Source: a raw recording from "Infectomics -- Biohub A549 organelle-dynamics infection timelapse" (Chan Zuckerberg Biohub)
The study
Live human A549 lung adenocarcinoma cells carrying a fluorescent organelle reporter and a viral-infection sensor are imaged over time on the Mantis label-free and light-sheet microscope, uninfected or infected with Zika or dengue virus. The collection was made to follow organelles during infection; for this marker the record lists 12 uninfected and 12 dengue fields.

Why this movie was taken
It is one of the dengue fields (MOI 5), not chosen for what it shows. Top panel: fluorescence, green = TOMM20 (mitochondria), magenta = mCherry infection sensor. From general knowledge, not the record, such sensors are anchored in the endoplasmic reticulum and move into the nucleus once the viral protease cuts them. Bottom panel: label-free phase of the same field, one plane. 33 frames, 28.3 min apart, from 3.5 to 18.58 h after infection (taking the archive's time as that of the first frame); 0.178 µm per pixel. Fluorescence is a projection that may not span the full cell depth, shown with gamma 0.7 and fixed contrast; the brightest parts can saturate. Bleaching, drift and focus are uncorrected. Other C4 fields may overlap this one.

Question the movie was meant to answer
Do sensor distribution, mitochondria and cell shape change over these hours after dengue virus addition, and if so when and in which cells?

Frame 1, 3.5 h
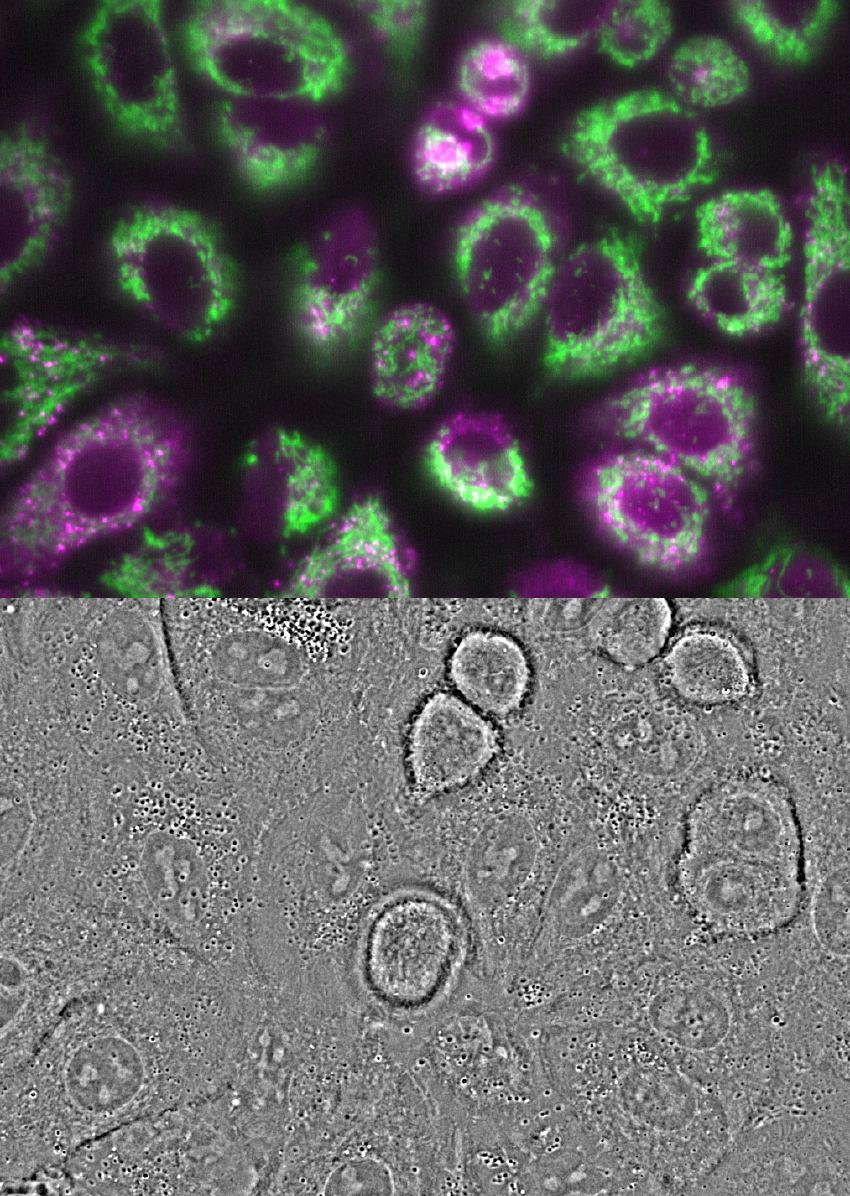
These A549 cells, an epithelial lung line, are being followed through what should be early dengue infection. TOMM20, a receptor of the import machinery on the mitochondrial outer membrane, outlines a dense network of short threads and grains packed around each nucleus. Dengue is known from other work to enter by endocytosis, translate its RNA at the ER and remodel ER membranes for replication. Its NS2B-NS3 protease should cut the sensor and let mCherry enter the nucleus, so the experiment asks when that happens and whether mitochondria and cell shape follow.

At 3.5 h most cells are spread and look healthy, with intact nuclei and nucleoli in phase. The sensor varies widely: many cells carry faint mCherry, others bright perinuclear puncta, perhaps sensor held in lysosomes, where mCherry resists degradation. Several nuclei already hold a diffuse haze, strongest in two neighbouring cells. Protease is probably scarce this early, so I take this as baseline leak, expression differences or out-of-focus ER, and only a rise within a cell would argue for cleavage.

Rounding is not yet a sign of infection either. One compact pair with separate nuclei is probably newly divided daughters, and a rounded cell with mitochondria scattered throughout may be in mitosis. Two adjoining round cells with intense mCherry could be stressed or simply high expressers.

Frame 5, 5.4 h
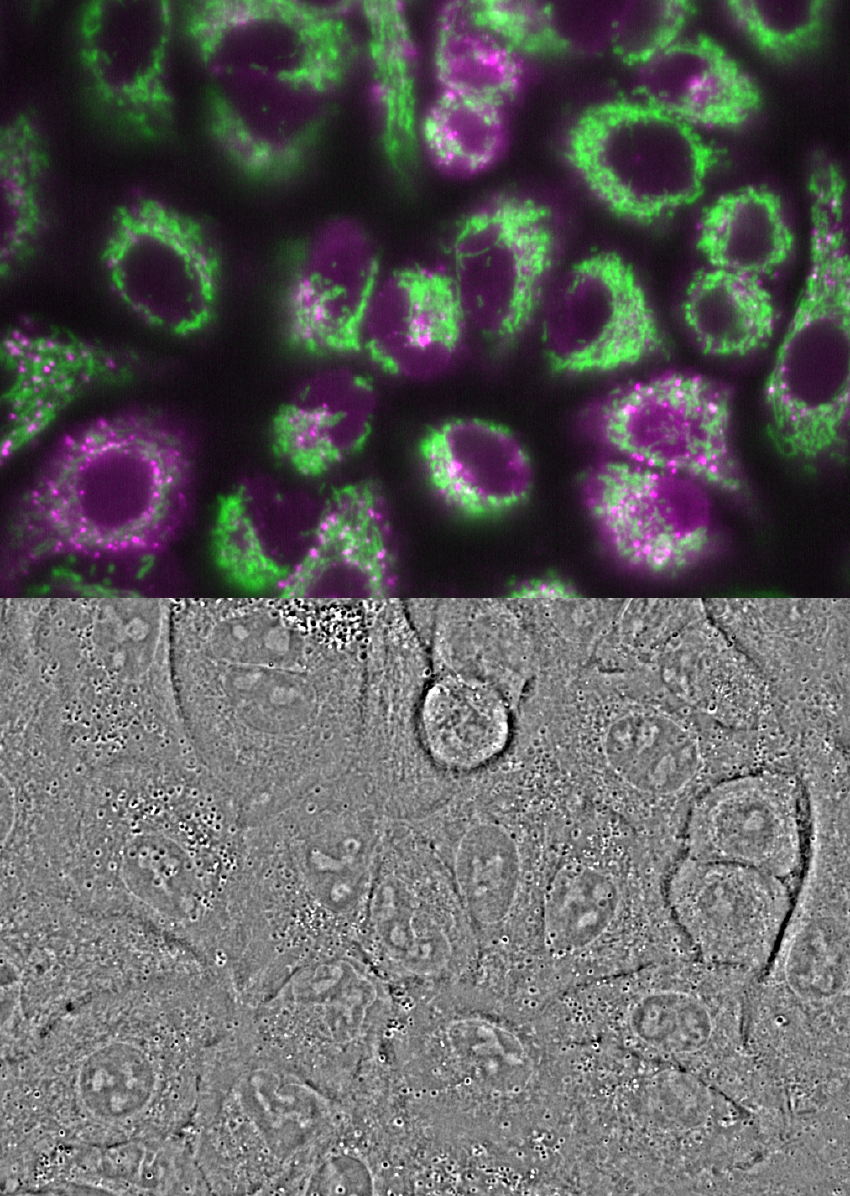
The field is still governed by the cell cycle, with no visible sign of infection. The rounded cell with scattered mitochondria was indeed in mitosis: by 4.0 h it had split into two round daughters, and by 4.4 h both had largely flattened, with nucleoli visible again by 5.4 h. Their mitochondria regathered beside each nucleus, with mCherry puncta clustered among them, probably as microtubules rebuilt around the centrosome and drew lysosomes inward.

Two rounded neighbours near the upper edge also spread. Of the intense mCherry pair, the upper cell flattened while the lower stayed round, and both dimmed, partly because a thinner cell projects less signal. That recovery makes stress less likely than I suggested, and they may be daughters too. The compact pair remains slow to spread.

Nuclear haze shows no sustained, field-wide rise. The new daughters' nuclei carry some, but open mitosis could let soluble mCherry in without viral cleavage. Mitochondria shift from rings to crescents in some cells without obvious fragmentation, probably as cells move.

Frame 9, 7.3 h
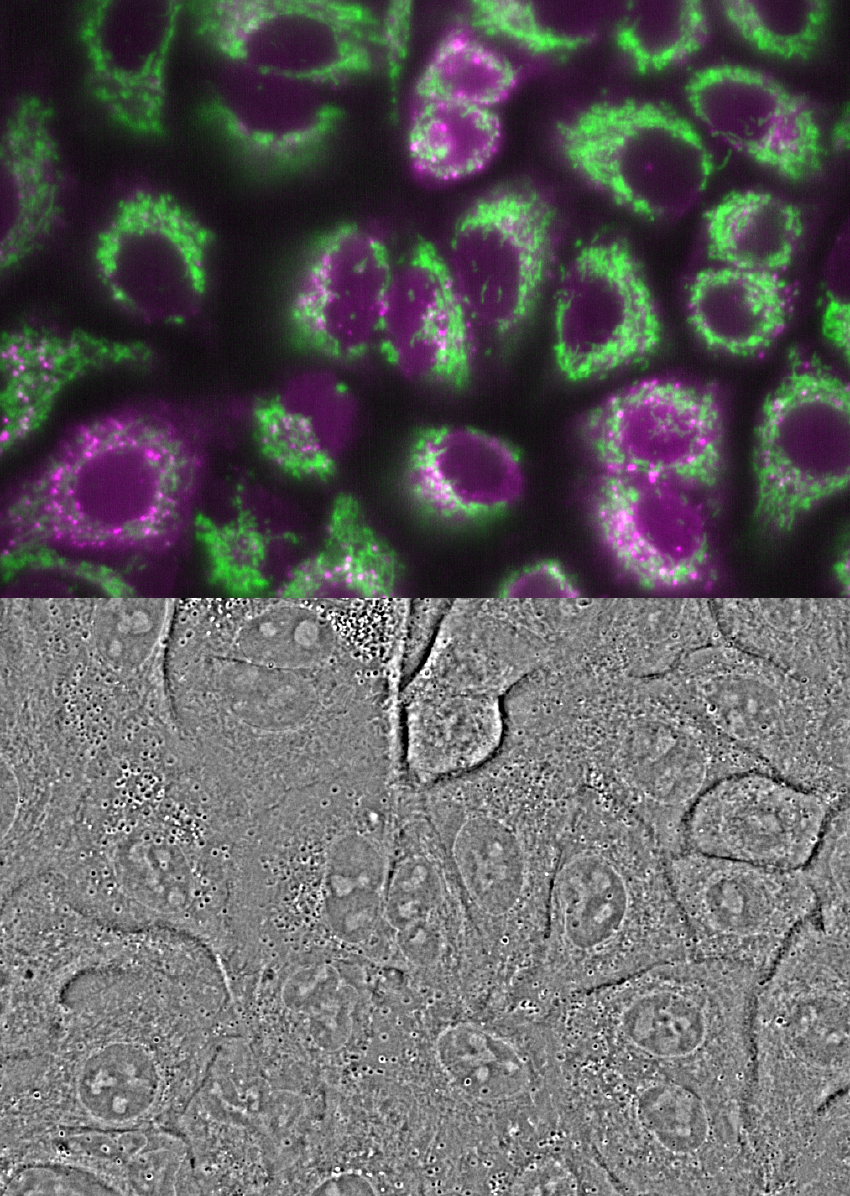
Cell spreading and mitochondrial repositioning still dominate, and no cell shows a clear switch to cleaved sensor. In the compact right-hand pair the lower cell spreads while its partner stays raised, which fits delayed spreading after division. The lower cell of the high-mCherry pair near the upper edge turns angular where it meets its neighbours but remains raised, so it has not yet built broad adhesions. The elongated cell beside the right-hand pair draws in its long process and becomes compact, through migration or as early retraction before a division.

Mitochondria in the two central neighbours spread from one-sided clusters to flank the nucleus, probably along microtubules. Threads persist, some crossing nuclei, which argues against wholesale fragmentation.

Diffuse mCherry over nuclei hardly changes. It rises by about a quarter at most in the central neighbours and the bright lower-right pair since 5.4 h, and stays low in the large upper-right and left cells. Mitochondria and puncta moving aside or small focus shifts could account for this, and the bright pair already had haze. Early cleavage is possible, but only a continued rise within individual cells would support it.

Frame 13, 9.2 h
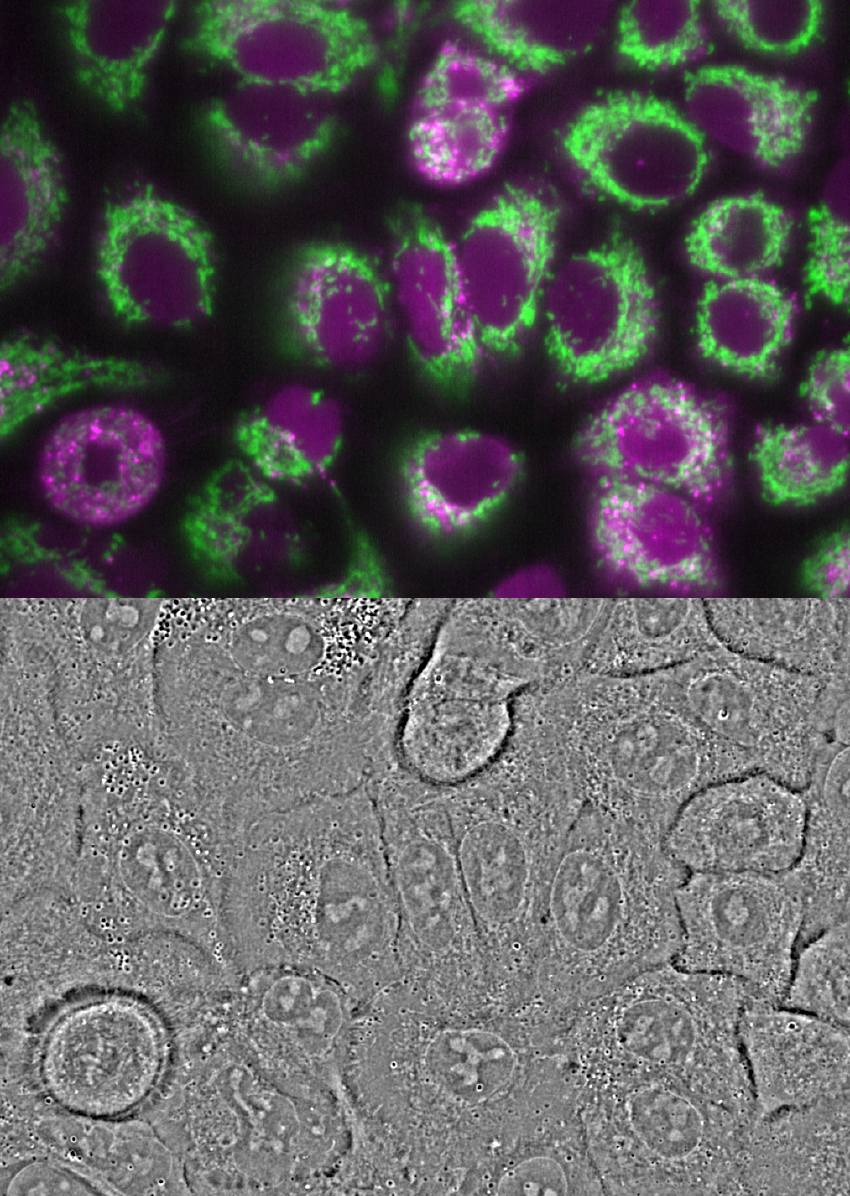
Cell division continues through this stage of dengue exposure. The spread cell at the right edge rounded up by 7.7 h, with TOMM20-labelled mitochondria dispersed around a dark centre, probably chromosomes, and had split into two round daughters by 8.2 h. By 9.2 h they were flattening with mitochondria beside their nuclei, again within about an hour. Their nuclei look hazier than the mother's, which fits mCherry entering during open mitosis, though thicker, compact daughters could also project more signal.

The high-expressing cell at lower left follows: its nucleus becomes indistinct in phase by 8.7 h, and by 9.2 h the cell is round, with mitochondria and puncta encircling a dark core. This is probably prometaphase or metaphase, not cytopathic rounding.

Sensor also starts to build up in interphase nuclei. Nuclear mCherry in the central neighbours is about 40 to 60% above its 7.3 h level, and the granule-rich upper-left cell begins to rise too, while the right-hand pair and the large upper-right cell change little. These nuclei are intact, so mitosis cannot explain it, making them candidates for early cleavage. Another ER-anchored dengue sensor with a nuclear localisation signal also began moving to nuclei at about 8 h [PMC9640912]. The lower upper-edge cell remains raised, and mitochondrial threads persist in interphase cells.

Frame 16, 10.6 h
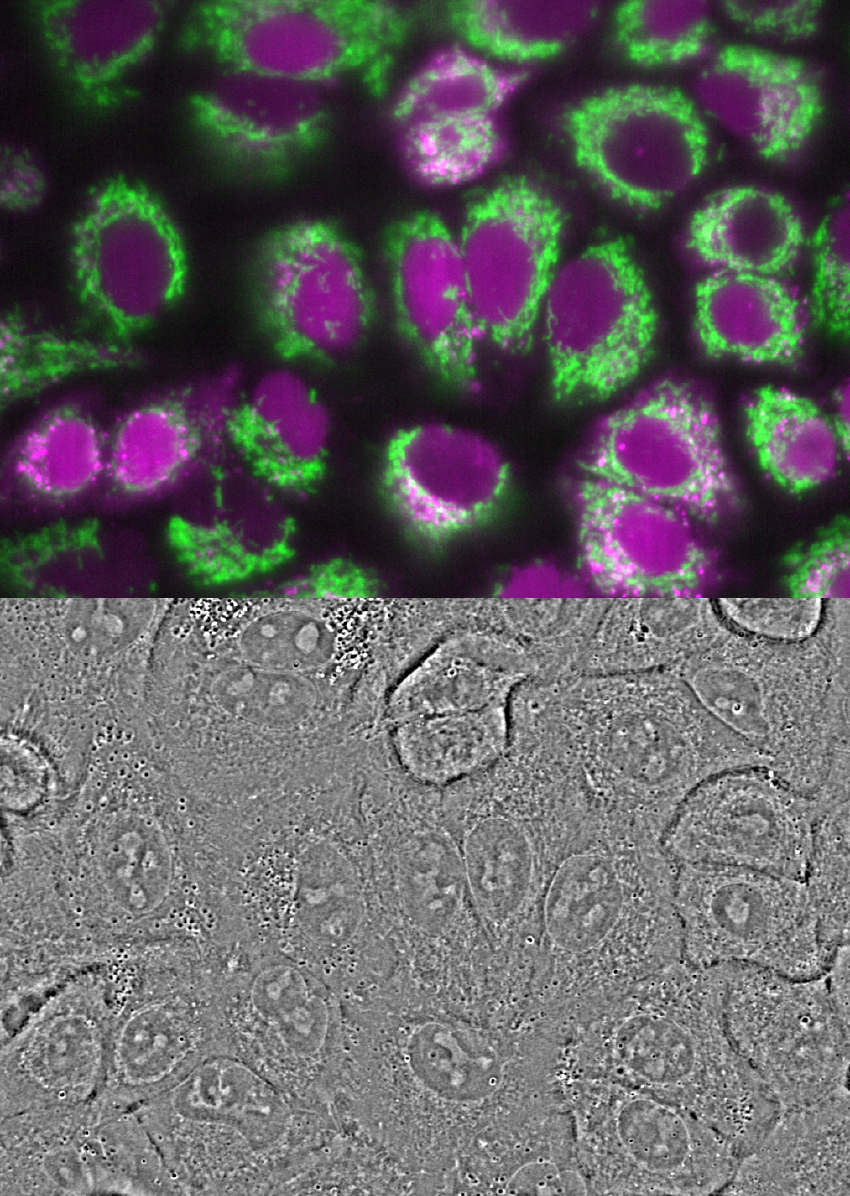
The high-expressing lower-left cell divides, and its daughters show how the sensor reaches the nucleus. At 9.6 h they are separate, with diffuse mCherry throughout the cytoplasm and no clear nuclear excess; by 10.1 h, one frame later, mCherry is concentrated in both nuclei, and by 10.6 h the cells have flattened and nucleoli are visible. That order suggests import through rebuilt nuclear pores, probably driven by a nuclear localisation signal, rather than only the passive entry during open mitosis I proposed. It implies a soluble pool. Daughters in uninfected fields of this experiment rebuild dark nuclei, which points to viral protease as its source.

Nuclear mCherry also strengthens in interphase cells without division, by about half or more since 9.2 h in the left central neighbour and the cells either side of it, and about twofold in the lower cell of the right-hand pair. These are better candidates for early protease activity. Nuclei such as the one in the large upper-right cell and the upper one of the right-hand pair stay dim, so the response is uneven.

TOMM20 threads persist in these cells. Cells at the left edge and upper-right corner round by 10.6 h, probably entering mitosis, while the upper-edge pair stays raised.

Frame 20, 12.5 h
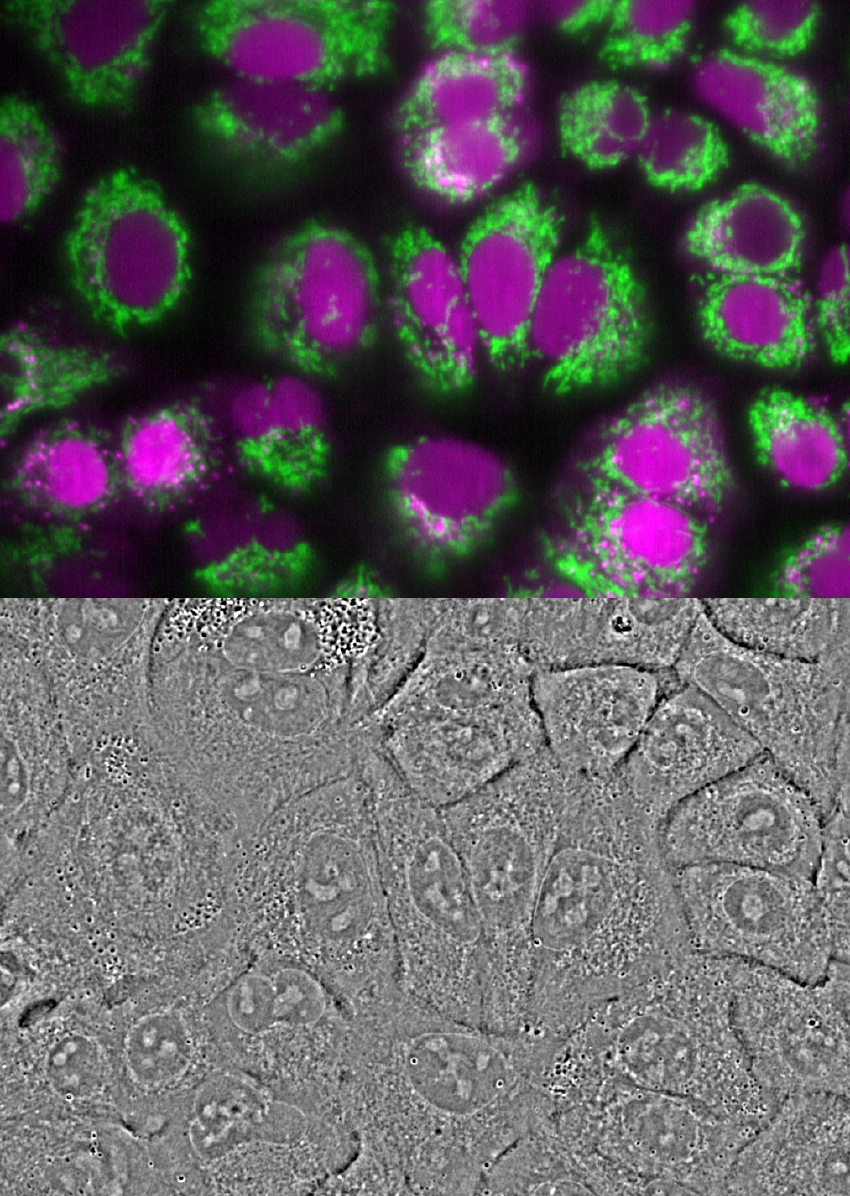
Soluble mCherry is now accumulating in interphase nuclei, the best sign so far that dengue protease is cutting the ER-anchored sensor. In the high-expressing lower-right pair, nuclear signal roughly doubles from 10.6 h, most steeply after 11.5 h, with the lower cell half an hour to an hour ahead. Both nuclei stay intact in phase, so mitotic entry cannot explain it. The small cell beside them, most central neighbours and the lower-left daughters also brighten, although the left central neighbour levels off. Uninfected fields imaged over the same hours keep dark nuclei, so background cleavage is not enough. Timing and amount differ between cells, probably with viral dose and sensor expression.

The large upper-right cell, which had little nuclear sensor, rounds by 11.5 h, splits by 12.0 h and is respreading by 12.5 h. Its daughters' nuclei are still relatively dim, as expected if the mother had released little sensor. The slow high-mCherry pair near the upper edge finally flattens, and mCherry becomes clearer in its nuclei, partly because mitochondria and puncta move aside.

TOMM20 threads persist around the brightening nuclei, and these cells remain spread, so sensor relocation precedes any obvious mitochondrial collapse or cytopathic rounding.

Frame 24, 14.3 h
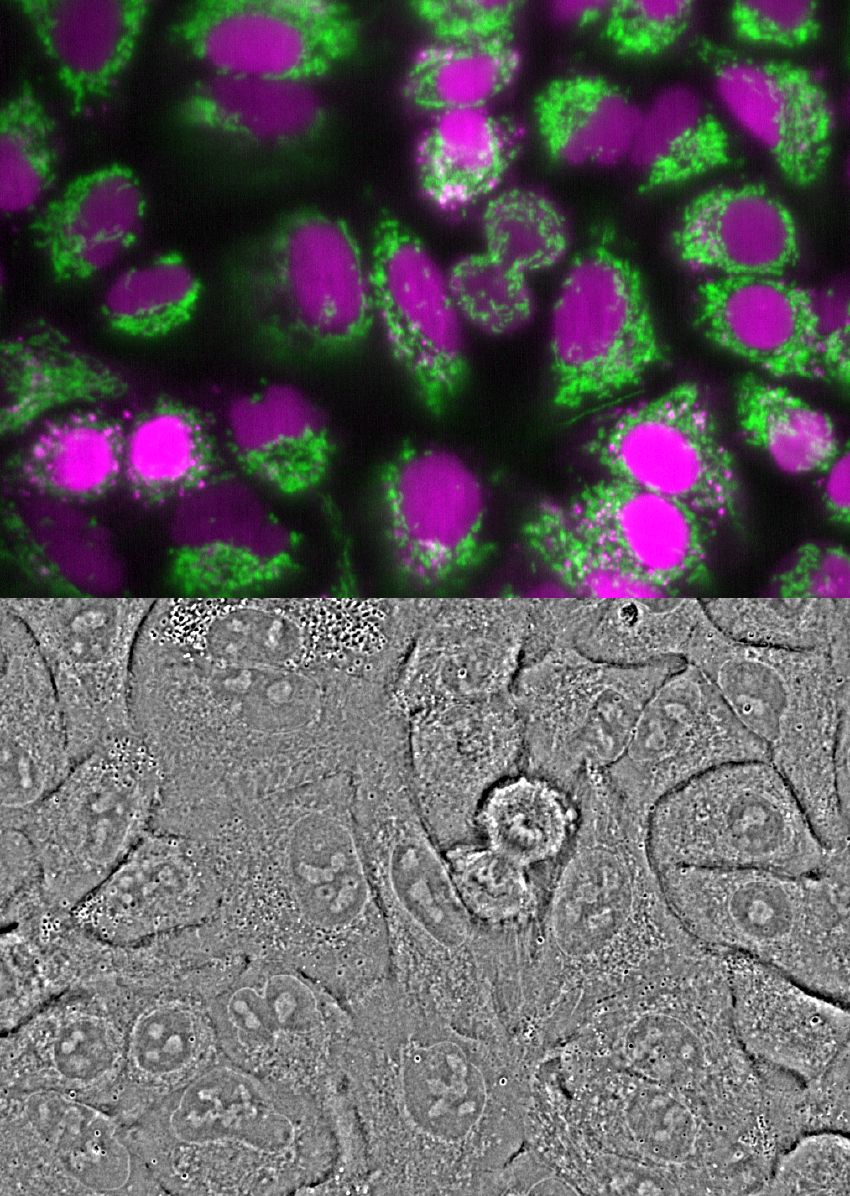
Nuclear sensor keeps accumulating in intact interphase cells, as expected if dengue protease activity is increasing. The lower-right pair's nuclei reach saturation, the upper cell catching up after 12.9 h. Both nuclei of the upper-edge pair gain about half again since 12.5 h, the lower slightly ahead, and the previously dark upper nucleus of the right-hand pair doubles. Many other nuclei are weaker but still brighter than those in uninfected fields, so release is widespread and unequal.

The middle cell of the central trio shows that this pool is soluble. Its bright nucleus lasts until 13.4 h; by 13.9 h the cell retracts and nuclear mCherry disperses, probably on envelope breakdown, and by 14.3 h two rounded daughters hold it dimly throughout. A large left cell also divides, by 13.4 h, so infection has not stopped the cycle here.

The upper-right daughters' nuclei gain mCherry gradually over the two hours after their division. With so small a pool inherited from their mother, they probably follow continuing release rather than a burst of re-import. TOMM20 threads persist around the brightest nuclei.

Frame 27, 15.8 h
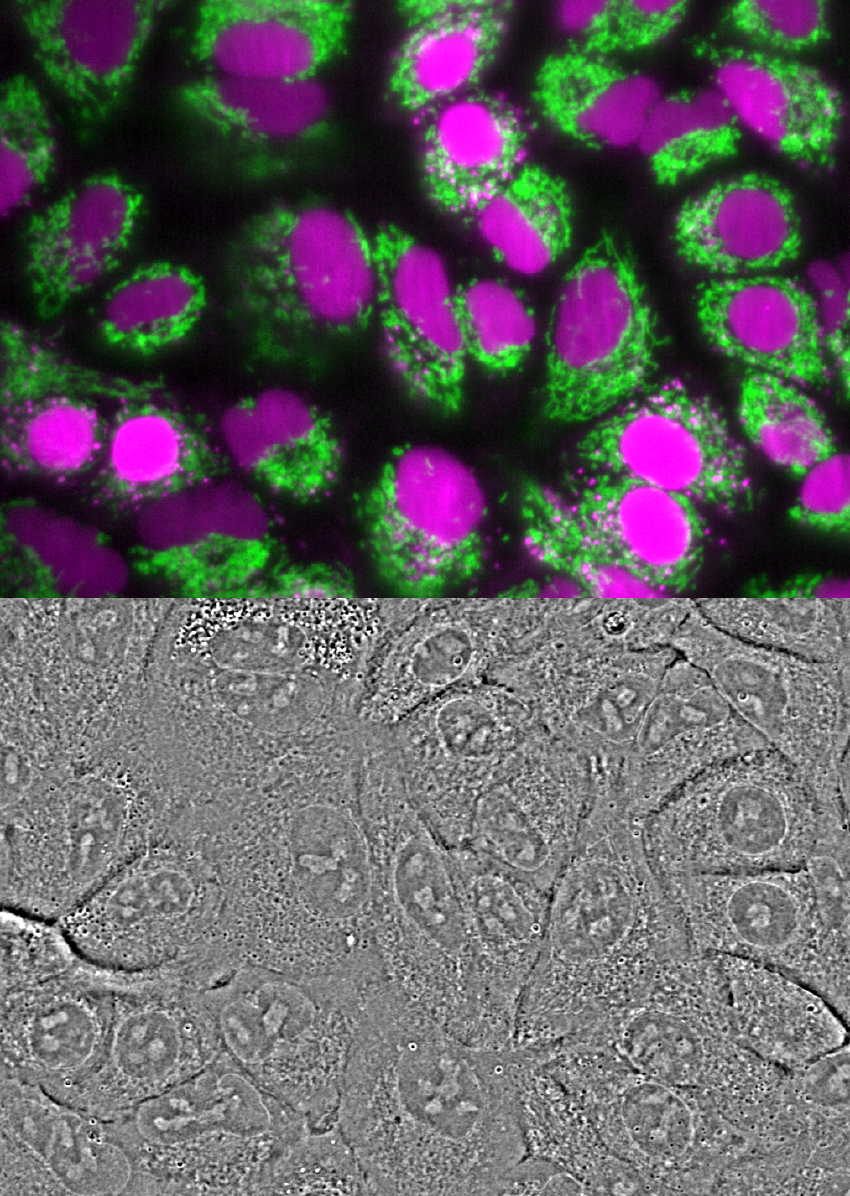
The newly divided central daughters show import separated from sensor cleavage. At 14.3 h they hold mCherry dimly throughout; by 14.8 h both have flattened and mCherry is concentrated in their nuclei, with nucleoli clear by 15.8 h. Refilling within one frame interval suggests re-import of the mother's already soluble pool, probably through rebuilt pores. Interphase nuclei have brightened over hours, so release of soluble sensor, rather than transport, probably limits them.

That slower release continues without division. The lower central cell's nucleus brightens by about half, now the largest visible interphase gain, and in the upper-edge pair the upper nucleus follows its partner into saturation by 15.3 h. The lower-right pair is already saturated, so any further rise there is hidden. The right-hand pair's upper nucleus gains about a quarter and its lower one less. Viral protease remains the likely cause, since nuclei in uninfected fields are still dark at these hours.

Mitochondria regather beside the daughters' nuclei, and long TOMM20 threads are clear in the right central neighbour. High nuclear sensor still coexists with spread cells and intact nuclei, without obvious cytopathic change.

